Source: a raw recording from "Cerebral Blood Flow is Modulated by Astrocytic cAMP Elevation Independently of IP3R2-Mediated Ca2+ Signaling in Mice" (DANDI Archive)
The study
Astrocytes wrap the brain's blood vessels. The authors ask whether raising astrocyte cAMP changes vessel diameter, and whether this needs calcium release through IP3R2. bPAC, a bacterial enzyme that makes cAMP under blue light, is expressed in mouse cortical astrocytes by AAV. IP3R2 knockouts, startle, whisker stimulation and control mice serve as comparisons.

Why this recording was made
One of many, it belongs to the control group for the bPAC mice. Male, 11 weeks, ketamine-xylazine anaesthesia; the file's strain field names an Itpr2 line, but the caption says only control. Somatosensory cortex is seen from above with a one-photon macroscope. Albumin-mScarlet labels plasma, so surface vessels are bright. Left: fluorescence. Right: smoothed change from the first 18 s, black -5% to white +5%, mid-grey none. Bright lines along both walls mean widening, dark lines narrowing; one of each means movement. Blue light is on 18.9-19.9 s; its camera leak can dim all vessels. The clip runs 0-119.2 s, 150 frames 0.8 s apart, each averaging four raw frames; it is an excerpt. Sideways shifts were corrected and broad brightness changes divided out; slow, even vessel brightening can come from background bleaching. Scale not recorded.

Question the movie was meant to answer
In a control mouse, does the width of surface vessels change around the blue-light pulse, and if so when, where and in which direction?

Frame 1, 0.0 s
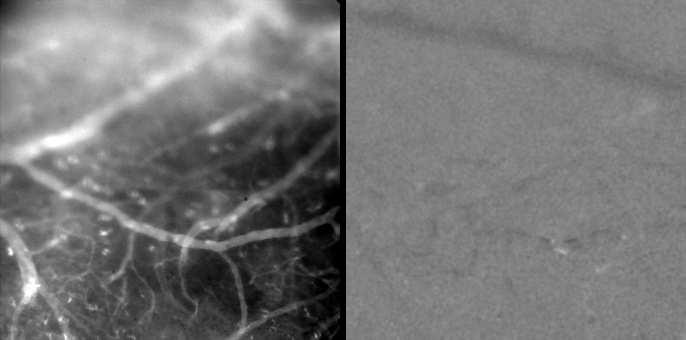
The surface vessels of the somatosensory cortex are at rest here, about 19 s before the blue light, with plasma filled by albumin-mScarlet so that each bright band reports the blood-filled lumen. Pial arteries feed the cortex through penetrating arterioles, and veins drain it. Smooth muscle around the arteries sets their width, while veins mostly follow pressure and flow passively. Astrocyte endfeet wrap vessels within the tissue and can release signals that alter muscle tone. The study asks whether astrocyte cAMP, made by bPAC, is such a signal. This control animal tests what light, anaesthesia and spontaneous vasomotion do without that drive, assuming it lacks functional bPAC, which the record does not spell out.

A wide, blurred trunk lies out of focus along one side, probably a large vein or a vessel under thicker overlying tissue; sharper branching vessels cross nearby, but artery and vein cannot be told apart with confidence. The focused vessels are close to their baseline width, because the change map is almost flat and no wall pair stands out. A small bright-dark patch sits where the focused trunk gives off its descending branch, which suggests slight tissue movement. A faint dark band follows a blurred strip that crosses the large trunk, probably an out-of-focus vessel holding slightly less plasma than its own average.

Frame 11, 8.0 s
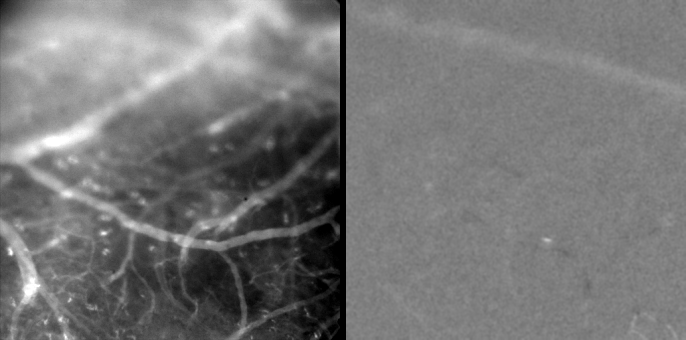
The surface arteries and veins in focus keep nearly the same width through this unstimulated stretch, about 11 s before the light, with no sustained pair of lines along both walls of any trunk or branch. The trunk is not perfectly still, however: around its branch point the far wall and the root of the descending branch brighten at 3.2-5.6 s and fade by 7.2 s, and by 8.0 s only a small bright spot remains and the descending branch has dimmed slightly. Because neighbouring walls change with opposite signs, slight movement fits better than relaxation of the muscle, and these changes show how much the branch point fluctuates without light.

The faint band crossing the blurred trunk fades from dark toward neutral over the first few seconds, then turns bright along the same course by 8.0 s. This fits an out-of-focus vessel, perhaps in the overlying dura. Because its whole course brightens rather than two walls, the likeliest cause is a shift in plasma relative to red cells, although blur could hide a width change. A tiny bright loop among the fine vessels may be similar plasma filling. Neither can involve the light.

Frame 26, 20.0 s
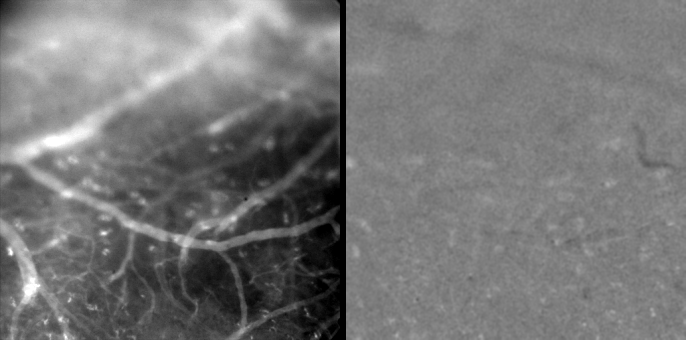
The focused vessels show no sustained change in width up to and just after the pulse, but the trunk shifts slightly before the light begins. From 16.0 to 18.4 s its far wall darkens from the crossing vessel to the branch point, while the opposite wall brightens faintly, the signature of a small displacement rather than narrowing. The pulse ended only about 0.1 s ago, so a delayed response would not show yet.

What else fluctuates is probably blood composition. A blurred vessel and its bent side branch darken together at 12.0 s and brighten together at 17.6 s, but at 14.4 s only the branch is bright, and by 20.0 s the branch is dark while the vessel it joins is near neutral. These reversals begin before the light and fill the lumen, fitting passing changes in the ratio of plasma to red cells under slow or uneven flow, although blur could hide small width changes. The partial independence suggests streams of differing haematocrit. The band over the large trunk also turns dark, supporting this reading.

Scattered puncta between the fine vessels brighten slightly at 20.0 s. The light is already off, so its leak cannot explain them; a short-lived photochemical change in labelled or autofluorescent cells is a guess.

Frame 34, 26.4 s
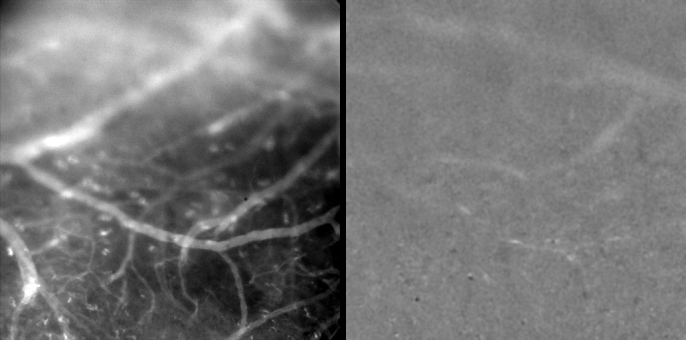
The trunk widens slightly and briefly at its branch point after the pulse. From 20.8 s both its far wall and the root of the descending branch opposite brighten more than the lumen between them, and by about 25 s, 5 s after the light, this short stretch is nearly 3% wider, against about 0.5% scatter at rest. By 26.4 s the signal is weakening. A paired gain fits local relaxation of arterial muscle better than movement, although a thicker plasma layer along the walls could look the same. Naive arterioles can dilate to blue light under ketamine-xylazine (PMC5290324), so light is a possible cause; but the same wall was darkening just before the pulse, so a spontaneous fluctuation is as likely. Along the descending branch and the side limb only one wall gains, and the rest of the trunk changes by about 1-2% at most.

Blood composition keeps fluctuating. The bent side branch loses its darkness by 23.2 s, while at 26.4 s the broad band and the blurred vessels joining or passing below it brighten along their lumens, probably as plasma-richer blood passes. Similar reversals preceded the light. The bright puncta outlast the light by several seconds and then largely fade.

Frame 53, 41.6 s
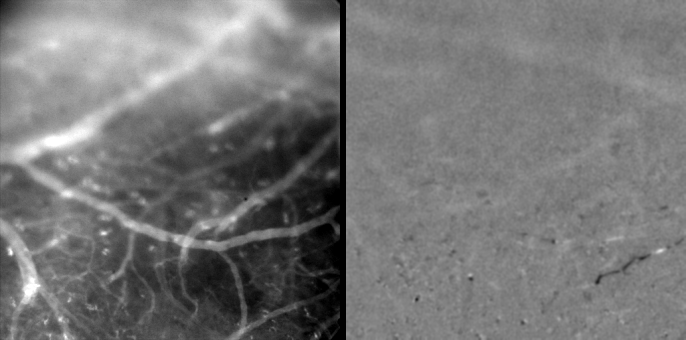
Red cells have probably packed or stalled in one fine vessel beside the trunk's side limb, pushing labelled plasma out of part of its course. Between 36.8 and 38.4 s, about 18 s after the light, almost the whole jagged stretch darkens at once, while a short segment farther along turns bright, and both persist at 41.6 s. So abrupt a switch fits a plug or a rerouted flow better than gradual narrowing, and a weaker bright-dark pair in the farther part had been growing for some seconds beforehand. Confinement to one vessel argues against a general light response.

The branch point loses its brief widening by about 33 s. The middle of the trunk's side limb then brightens along both walls from about 33-36 s and is roughly 3% wider by 41.6 s, while the stretches on either side change less. This patchiness fits local vasomotion of an artery, or a changing plasma layer at its walls, rather than one response spreading along the vessel. The broad band fades, brightens at 33.6 s while the bent side branch stays neutral, then fades and partly returns, supporting separate streams of changing haematocrit.

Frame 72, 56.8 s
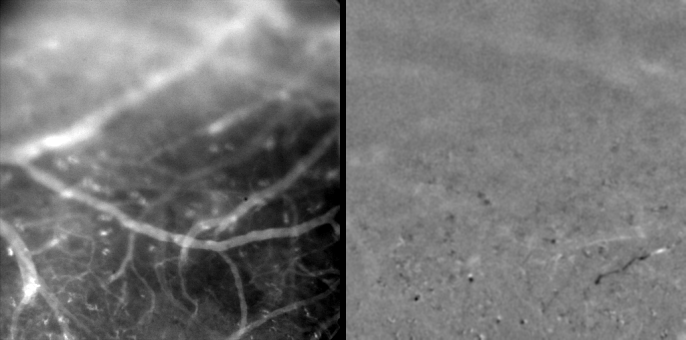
The middle of the trunk's side limb now widens on both walls, about 25 s after the light. Two parallel lines run along its walls at 43.2-45.6 s, brighter than the lumen between them, when this short segment is about 4% wider than at the start; it then eases to roughly 2% by 52.0-56.8 s, leaving one wall the clearer. Nearby stretches barely widen, so local vasomotion fits better than a wave of dilation. The branch point instead shifts: around 52.0-54.4 s its far wall darkens while the opposite wall brightens. A fine vessel below the trunk also darkens briefly, perhaps as red cells pass.

The jagged fine vessel keeps its dark and bright stretches in place, so a lasting stall or altered flow path fits better than a passing red-cell cluster, although focus or width changes remain possible.

In the blurred vessels, plasma fluctuations continue separately. The vessel below the broad band and a tributary meeting it brighten at 46.4 s and fade by 49.6 s, while the bent side branch stays near neutral. A hooked vessel then fills with plasma-richer blood from 49.6 to 54.4 s. The broad band peaks at 54.4 s, then retreats to a short patch.

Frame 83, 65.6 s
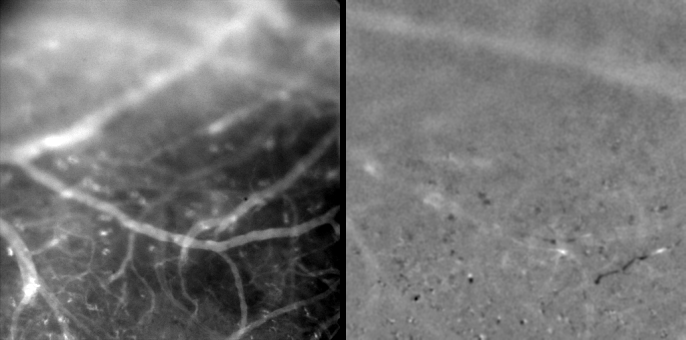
The focused trunk is shifting slightly at its branch point rather than dilating there, now about 46 s after the light. The upper wall darkens and stays dark from 58.4 to 64.0 s, while the lower wall of nearly the same segment brightens, and the vessel's centre has moved by only about 2% of its width. By 65.6 s the dark line is weaker and a bright spot sits at the lower edge of the branch point, too local to count as widening. The beginning of the side limb stays a little wider, about 2-4%, with its lumen brighter too, so plasma filling may contribute.

A second blurred tributary also changes its filling abruptly. From 57.6 s its inner stretch, where it nears the vessel below the broad band, is dark while its outer stretch gradually brightens, and both remain so at 65.6 s; red cells held up behind or beside a plasma-rich column would give this pattern.

At 65.6 s the broad band brightens along almost its whole course, while patches brighten along the focused trunk toward its junction with the blurred vessel. Passing plasma-rich blood would explain both, although a small focus change could also affect several vessels. The bent side branch is slightly dark. The jagged vessel keeps its dark and bright stretches for more than 25 s.

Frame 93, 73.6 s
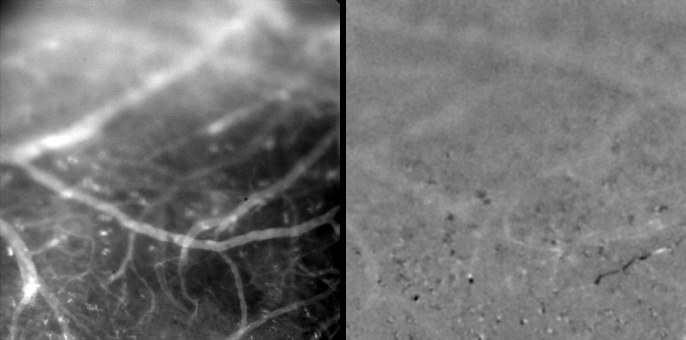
The plasma-to-red-cell ratio keeps shifting between vessels, almost 54 s after the light, and one change is seen to travel. A bright streak moves slowly along the nearer half of the broad band from 65.6 to about 72 s, toward the end where the blurred vessels meet it; a moving front is what passing plasma-rich blood would give and relaxation of muscle would not. The band as a whole dims by 68.0 s, brightens at 71.2-72.0 s and fades by 73.6 s. The patches along the trunk toward its junction with the blurred vessel disappear. The tributary that had been dark in its inner stretch returns to neutral at 68.8 s, about 11 s after it changed, as expected when a hold-up clears.

From 69.6 s the trunk's side limb brightens across its lumen and is about 2-3% wider in places; plasma filling and slight widening cannot be separated here. The branch point stays displaced: the bright spot weakens and the dark upper wall is less clear, but the lower wall remains bright.

A fine V-shaped vessel below the trunk darkens around 67.2-71.2 s and then recovers, perhaps as red cells pass. The jagged vessel keeps its dark and bright stretches, with only brief flickers in strength.

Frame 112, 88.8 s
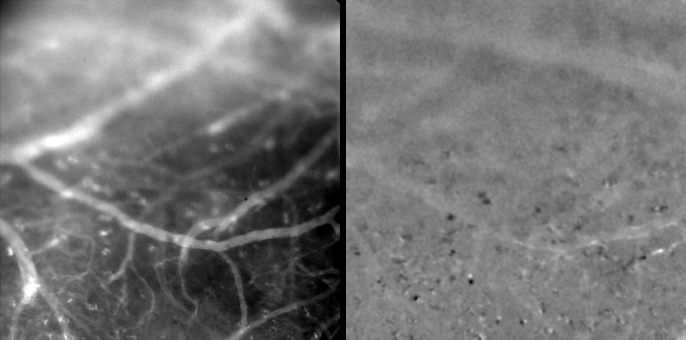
The middle of the trunk's side limb widens again, more than before. A short bright segment on one wall at 76.0 s becomes two parallel lines by about 81-84 s, brighter than the lumen between them, and this segment is then 5-6% wider than at rest, against 0.6% scatter. By 88.8 s it has begun to narrow while brightness spreads along the limb and faintly through the branch point. Because both walls gain over a short stretch with little sideways shift, local relaxation of arterial muscle is the best reading; a thicker plasma layer at the walls remains possible. Starting about 56 s after the light and affecting the same segment that swelled earlier, it looks like spontaneous vasomotion.

The jagged fine vessel partly reopens. Between 88.0 and 88.8 s, after about 50 s, the end of its dark stretch nearest the trunk clears abruptly and its far end brightens, while the middle stays dark. Plasma has probably re-entered the ends around a column of red cells that remains.

A blurred vessel below the broad band brightens along its lumen at 84.0-86.4 s, then dims, while the bent side branch turns dark from 86.4 s and the band stays bright, again suggesting separate streams of changing haematocrit.

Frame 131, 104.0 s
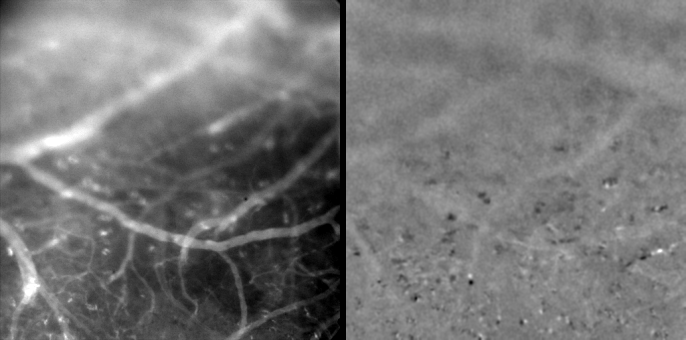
The trunk's side limb relaxes back toward its resting width, now 84 s after the light. Its paired lines break up after 91.2 s, and the middle segment falls from about 4% to under 2% above baseline by 96 s, leaving faint traces at 104.0 s. A rise and fall over about 20 s fits slow, local vasomotion rather than a lasting response to the pulse. The branch point keeps its small shift, with a short line on one wall only.

Plasma-richer blood enters the blurred vessel below the broad band in separate episodes: its lumen brightens at 91.2 s, fades to near neutral by 99.2 s, then brightens again by 104.0 s along most of its length between the band and the focused trunk. The bent side branch joining it is dark at first and neutral by 96-98 s, and the broad band stays bright. These independent changes make uneven red-cell partitioning a better guess than background bleaching, although blur could hide width changes.

The jagged vessel stays dark in its middle throughout, while the dark part slowly retreats from the end nearest the trunk and the far end stays bright. This fits a persistent red-cell column eroded from one side; individual capillaries are known to stall spontaneously and repeatedly (PMC12340613).

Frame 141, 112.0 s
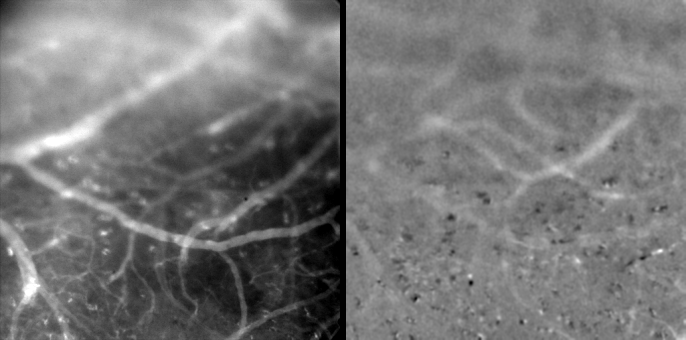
Plasma-rich slugs pass along the blurred vessel below the broad band, and then a stronger one fills its connected network, now 92 s after the light. The vessel is near neutral at 105.6 s. At 107.2 s it brightens first in the part nearest the focused trunk, and by 108.0 s along its whole length; at 109.6 s a second pulse is strongest in the part toward the band. A third rise begins near the focused trunk at 111.2 s while the far part is still dim. The repeated order, near part first, fits flow away from the focused trunk toward the band and weakens background bleaching or focus change as explanations.

At 112.0 s the vessel brightens strongly, along with several fine vessels meeting it, some barely visible in the fluorescence. Their lumens brighten as single bands rather than paired walls, so fewer red cells fit better than dilation, although blur could hide thin walls. The fine vessels more likely feed it than receive from it. The bent side branch stays near neutral.

The trunk's far wall darkens for a few seconds around 108 s near its branch point, which measures about 2% narrower; a small shift or a brief local narrowing could both explain this. The jagged vessel's altered filling persists.

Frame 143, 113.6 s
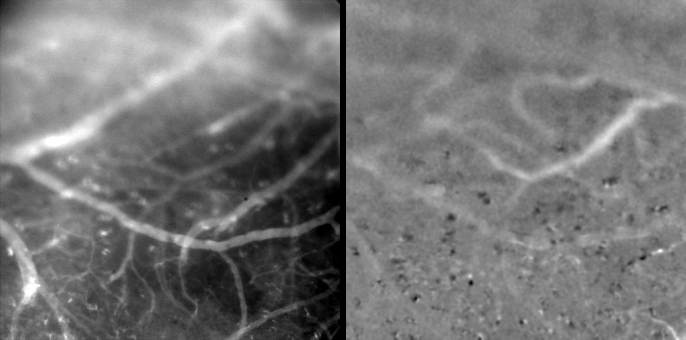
The blurred vessel below the broad band is probably a venule that collects plasma-rich blood from fine tributaries and carries it away from the focused trunk, toward the end of the broad band. The fine vessels meeting it, including a short bright segment on the trunk side, are strongest by 112.8 s and fade by 113.6 s. The part nearest the trunk also peaks at 112.8 s, while the far arm, close to the band, is brightest only at 113.6 s, about 0.8 s later. A nearby hooked vessel shows the same order, its far arm filling as its near arm fades.

This convergent sequence is what drainage into one vessel would give, and it repeats the order of the weaker slugs just before. Such fast filling of whole lumens fits a brief drop in red cells shared by several vessels better than muscle relaxation, though blur could hide slight distension.

The focused trunk forms no clear wall pair, almost 94 s after the light; the start of its side limb brightens across its lumen, probably with plasma.

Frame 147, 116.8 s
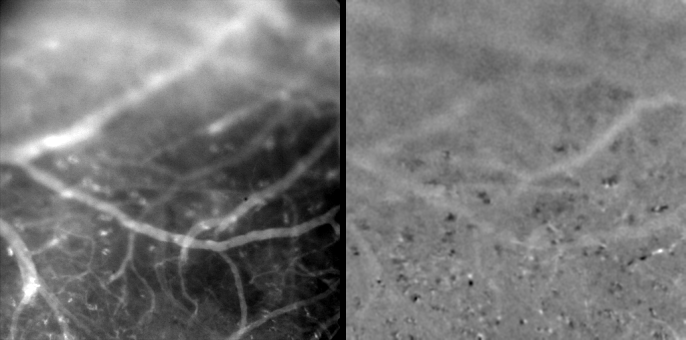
The blurred vessel below the broad band is washing out its plasma-rich blood, and the order of clearing supports its reading as a collecting venule. Its tributaries empty first: the hooked vessel and the limb on the blurred trunk's side fade by 114.4 s, while the main vessel dims more slowly. The short limb nearest the focused trunk brightens again at 114.4-115.2 s, then fades by 116.0 s, as if delivering a small late slug. By 116.8 s the remaining signal lies mainly in the vessel's middle and far parts, as expected if flow leaves away from the focused trunk. Slower clearance could also reflect the vessel's larger volume, so direction remains an inference. The bent side branch joining it is only slightly bright.

The rapid reversal argues against background bleaching and fits a brief fall in haematocrit, although a small passive distension remains possible in these blurred vessels. The focused trunk's side limb brightens faintly and broadly across its lumen and stays a few per cent wider than at rest near the branch point, without two clear walls. Almost 97 s after the light, nothing new in the focused vessels can be tied to the pulse.

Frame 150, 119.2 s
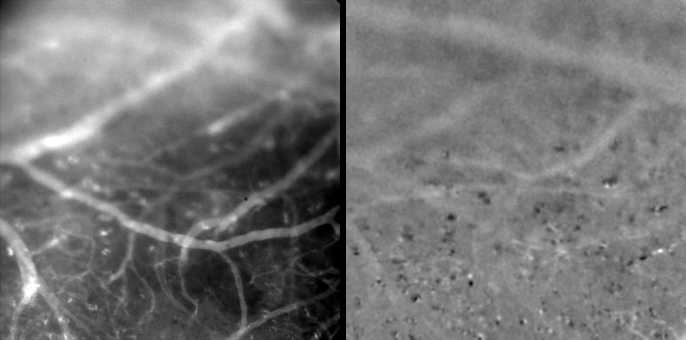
The blurred vessel below the broad band keeps exchanging plasma-rich for red-cell-richer blood, and the end of the clip complicates its flow direction without overturning it. Its far arm, near the broad band, fades by 117.6 s while the oblique middle stays bright; the part nearest the trunk is dim at 117.6 s and brightens again by 118.4-119.2 s as the middle fades. A new slug entering at the trunk end fits flow toward the band, as in the earlier slugs, but a single slug leaving by the far arm should clear there last. Mixing with another stream near the far arm would reconcile the two, so drainage away from the trunk is probable rather than certain.

The broad band, weak at first, brightens along almost its whole course at 119.2 s, again suggesting separate streams.

The trunk's side limb loses most of its broad brightness, leaving thin, unpaired traces and a width only about 1-2% above the start. The jagged vessel's middle stays dark. About 99 s after the light, the focused vessels show no large or lasting change in width. The blurred vessels' widths remain unresolved.

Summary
Smooth muscle sets the width of pial arteries, while veins follow pressure and flow more passively. Astrocyte endfeet can influence arterial tone, and this control tests what light and spontaneous fluctuations do, presumably without functional bPAC. Labelled plasma reports the lumen, so a vessel can brighten by widening or by holding fewer red cells.

The focused trunk, probably an artery, changed width only locally and by a few per cent. Its branch point brightened on both walls from 20.8 s and was nearly 3% wider at about 25 s, then recovered. The middle of its side limb widened on both walls by about 4% at 43-46 s and 5-6% at 80-84 s, each time easing to about 2% or less. The branch point also shifted by about 2% of its width from around 50 s.

Blurred vessels changed along whole lumens before and after the light, through varying haematocrit. The vessel below the broad band and its tributaries brightened most at 112.0-113.6 s. One fine vessel abruptly darkened at 37-38 s, partly cleared at 88.8 s and stayed dark in its middle to the end.

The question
Yes, slightly and locally: two-sided widening of nearly 3% at the trunk's branch point peaked about 5 s after the pulse, and the side limb widened about 25 and 63 s after it. I see no large or vessel-wide response and no lasting narrowing. For comparison, a bPAC recording shows a whole artery widening on both walls by about 5-6% between roughly 30 and 42 s.

The cause is not settled. Blue light alone can dilate arterioles in naive mice under ketamine-xylazine (PMC5290324), so a weak light effect at the branch point is possible. Spontaneous vasomotion is the simpler reading for the side limb: the swelling recurs late, moves between segments, and similar 3-4% patches appear at other times in this animal's recording with a 200 ms pulse. The 18 s baseline is too short to show how often such events occur without light, and one pulse cannot separate the two. A thicker plasma layer at the walls could also mimic widening.

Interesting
1. The blurred vessel below the band brightens near the focused trunk about 0.8 s before its far part, repeatedly, and streaks travel along the broad band. Moving plasma-rich blood explains this (fairly high confidence), and the vessel is probably a venule draining toward the band (moderate confidence). Labelling red cells and plasma together, with line scans, would test both.

2. A jagged fine vessel switches abruptly to a fixed dark-and-bright pattern, and a blurred tributary does so for about 11 s from 57.6 s. In the same animal's other recording the jagged vessel switches again, at about 60 s. Recurrent red-cell plugging or diverted flow is likely (moderate confidence); individual capillaries are known to stall repeatedly (PMC12340613). High-speed two-photon imaging with leukocyte and platelet labels would test it.

3. Puncta between the fine vessels brighten just after the pulse, for several seconds, less after the 200 ms pulse, then slowly dim. Slow dimming also occurs in other control recordings, so bleaching is likely; the brief brightening may be photochemical (low to moderate confidence). Some puncta might be perivascular macrophages that took up albumin, which is a guess; macrophage markers and recordings without blue light would test it.

